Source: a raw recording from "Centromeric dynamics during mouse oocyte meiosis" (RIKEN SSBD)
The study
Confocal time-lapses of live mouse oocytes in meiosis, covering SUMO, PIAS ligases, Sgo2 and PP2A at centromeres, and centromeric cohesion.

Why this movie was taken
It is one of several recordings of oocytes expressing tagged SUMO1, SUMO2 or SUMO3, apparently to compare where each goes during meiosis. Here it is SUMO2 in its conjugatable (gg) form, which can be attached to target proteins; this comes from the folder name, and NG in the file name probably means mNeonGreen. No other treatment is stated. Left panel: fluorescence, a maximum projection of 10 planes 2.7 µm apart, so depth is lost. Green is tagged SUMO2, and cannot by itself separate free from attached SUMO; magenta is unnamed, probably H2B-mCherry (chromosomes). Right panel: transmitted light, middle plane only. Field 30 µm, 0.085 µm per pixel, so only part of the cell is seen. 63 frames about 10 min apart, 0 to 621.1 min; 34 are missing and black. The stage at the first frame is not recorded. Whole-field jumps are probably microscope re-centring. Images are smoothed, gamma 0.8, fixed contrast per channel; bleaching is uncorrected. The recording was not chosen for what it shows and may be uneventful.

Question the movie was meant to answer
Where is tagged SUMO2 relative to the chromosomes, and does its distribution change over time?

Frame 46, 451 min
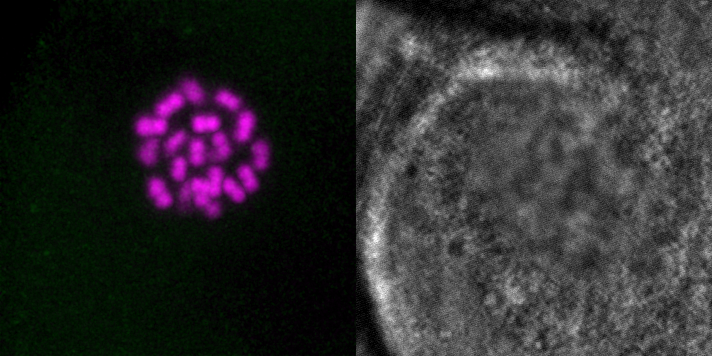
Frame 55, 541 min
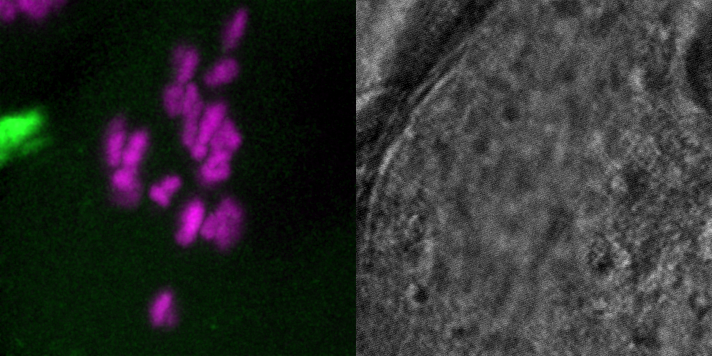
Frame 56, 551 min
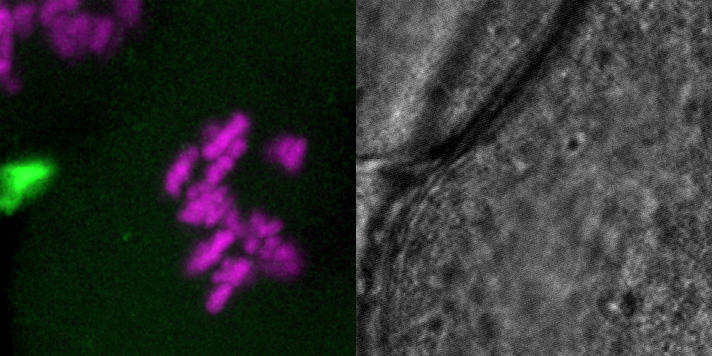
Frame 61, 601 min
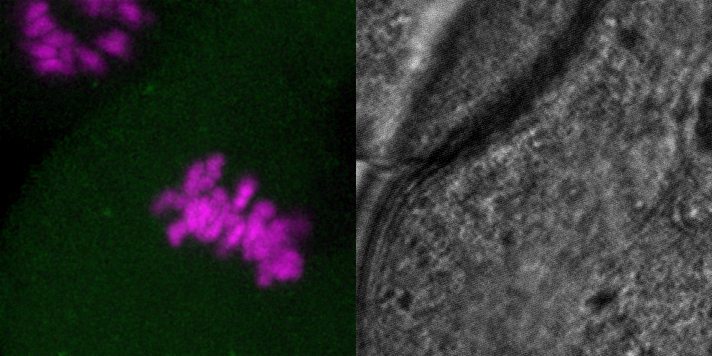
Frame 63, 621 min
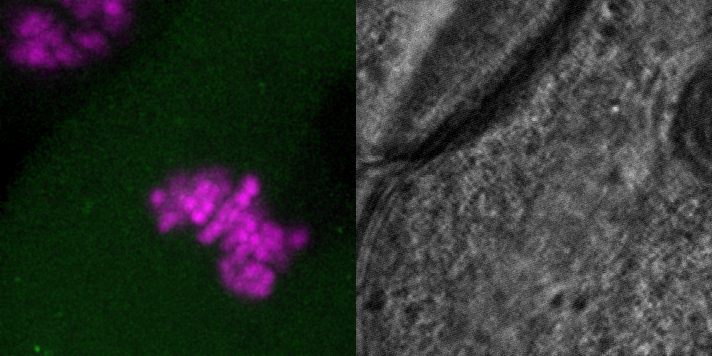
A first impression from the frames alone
A transient, very bright streaked SUMO2 body at the probable division bridge. Frames show: a streaked wedge, the brightest SUMO2 structure after nuclear breakdown, partly visible at 501-511 and clear at 541-551, pointing into the oocyte where the surface outlines converge. It is dimmer and rounder at 591 and absent at 601. It overlaps in time with chromosomal SUMO2 at 501-511, then outlasts it. Established: SUMO occurs on the central spindle of worm oocytes [PMC6679583]. Inference: this is probably midbody or central-spindle material, whose loss accompanies formation of the second-division plate. The overlap argues against a simple complete transfer from chromosomes to bridge.

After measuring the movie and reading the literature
SUMO-rich body at the egg–polar-body bridge
After the first division of the mouse egg cell, tagged SUMO, a small protein tag, forms one bright streaked body between the egg and its tiny sister cell in all five dividing cells watched; in the one cell where build-up could be followed cleanly it grew over about 50 minutes.

When a mouse oocyte completes its first division it stays joined for a time to the small polar body by a bridge. Is the bright SUMO2 wedge at the oocyte edge that bridge?

What could not be tested comes first: there is no microtubule or midbody marker, no non-conjugatable SUMO and no separate depth planes. Identity and mechanism are therefore inferred.

The wedge is real. In the main movie it is about 6 by 5 µm, roughly ten times the field level in frames 55-56, with no raised chromosome label. The field edge cuts it at 501-511 min, so its apparent growth there means nothing. It is dimmer by at least 44% and rounder at 591 and not found at 601 or 621.

It repeats in 5 of 5 dividing oocytes: the main movie, three more SUMO2 and one SUMO1. The SUMO3 oocyte shows no resolved division. In 4 of 5 the body is seen together with both chromosome sets, at the place where the cells meet. One body at one site and stage argues strongly against debris or a random aggregate. Its bands and dark line resemble the published meiotic midbody, so a midbody with flanking bundles is the best reading.

SUMO seems to arrive late. None is between the sets soon after separation in 3 of 3 views. A clean rise was followed in only 1 of 5 oocytes, L12: more than fourfold over 50 min, with steady area in the later part. Focus or field edges spoil this test in the others. In L12 chromosomal SUMO first rises, then fades, and the body gains about five times the whole chromosomal excess. Because maximum projections do not sum depth, this makes the chromosomes an unlikely main source, and no more than that.

Loss is weaker: seen in 2 of 5, not reached by the last frame in 2 of 5, undetermined in one. Exit from the imaged volume remains possible. The proposed link to the second-division plate is not supported: L12 and L8 keep the body while that plate re-forms.

SUMO at the mitotic midbody is already stated in print, and SUMO1 at the mitotic midzone. Endogenous SUMO2/3 was reported only on chromosomes at anaphase I in mouse oocytes, which fits late arrival. I found no oocyte report, but the probable source, Ding et al. 2018 (cited), could not be read and its Fig. 1E may show the body. This is a new case of a known kind; what may be new is the timing.

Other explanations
1. Aggregate of overexpressed tagged protein, about 10%: against, one body, same site and stage in 5 of 5 oocytes, two SUMO types; expression level may still raise its brightness.
2. Free SUMO trapped in, or non-covalently bound to, the dense bridge: about 30% as recruitment mechanism, compatible with a midbody location; untested.
3. Debris, autofluorescence or bleed-through, about 2%: against, 5 of 5 repeat and low red.
4. Chromosomes as main source, about 10%: SUMO does leave chromosomes over the same hour in L12, but the measured amount is several times too small, with the projection caveat.
5. Growth as a focus effect: about 20% for L12 frames 49-52; likely contributes in L12 47-49 and L8 57-58; field edge in main and L3.
6. Loss as exit from the 27 µm stack or field: about 40%.

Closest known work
Nearest: PMC7390632 (opened, passages): states that SUMO accumulates at the midbody in cytokinesis, function and substrates unclear; SUMO on KIF4A promotes abscission in human cells. Left as new: the oocyte bridge, and the delayed time course in one oocyte.
PMC9913629 (opened, passages): SUMO2 and PIAS3 have midbody fractions in cytokinesis; SUMO-modified Aurora B nearly absent there, which argues against Aurora B as the substrate.
PMC3474960 (opened, passages): in mitosis SUMO1 is at the midzone, SUMO2/3 on centromeres; here tagged SUMO2 is also at the bridge.
PMC11496499 (opened, passages): in mouse oocytes endogenous SUMO2/3 only on chromosomes at anaphase I; agrees with early absence here, no telophase listed.
PMC10654508 (opened, passages): structure and timing of the mouse oocyte midbody; no SUMO in passages returned; MKLP1 is on the midzone from anaphase onset.
PMC4616058 (opened, passages): SUMO protease SENP3 lies between separating chromosomes at anaphase-telophase I in mouse oocytes.
PMC6679583 (opened, passages): SUMO controls central-spindle proteins in worm oocyte anaphase; earlier stage, other animal.

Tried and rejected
Growth in the main movie from 501 to 541 min: field-edge effect. Position of the body after loss by registering transmitted images: unreliable (predicted spot in frame 61 on black background, green 0.04; L12 registration error 0.39), so I used a whole-field search with the junction in view. Segmentation of L14 frames 63-64 returned cytoplasm. Detector hits before division in L24 frames 3-12, L8 frame 2 and L14 frame 8 are not the bridge body; they show the detector is not specific by itself. A remembered paper id opened an unrelated heart review; a check gave nothing on the source.
Could display or projection make it? Maximum projection cannot create a bright compact body, but hides depth: its overlay on the single-plane transmitted junction is not proof of contact, and the overlap with polar-body chromosomes in L8 61-63 may be projection only. Smoothing and saturation (up to 15%) limit the fine banding. Black frames leave the onset and loss times loose by up to 40 min.

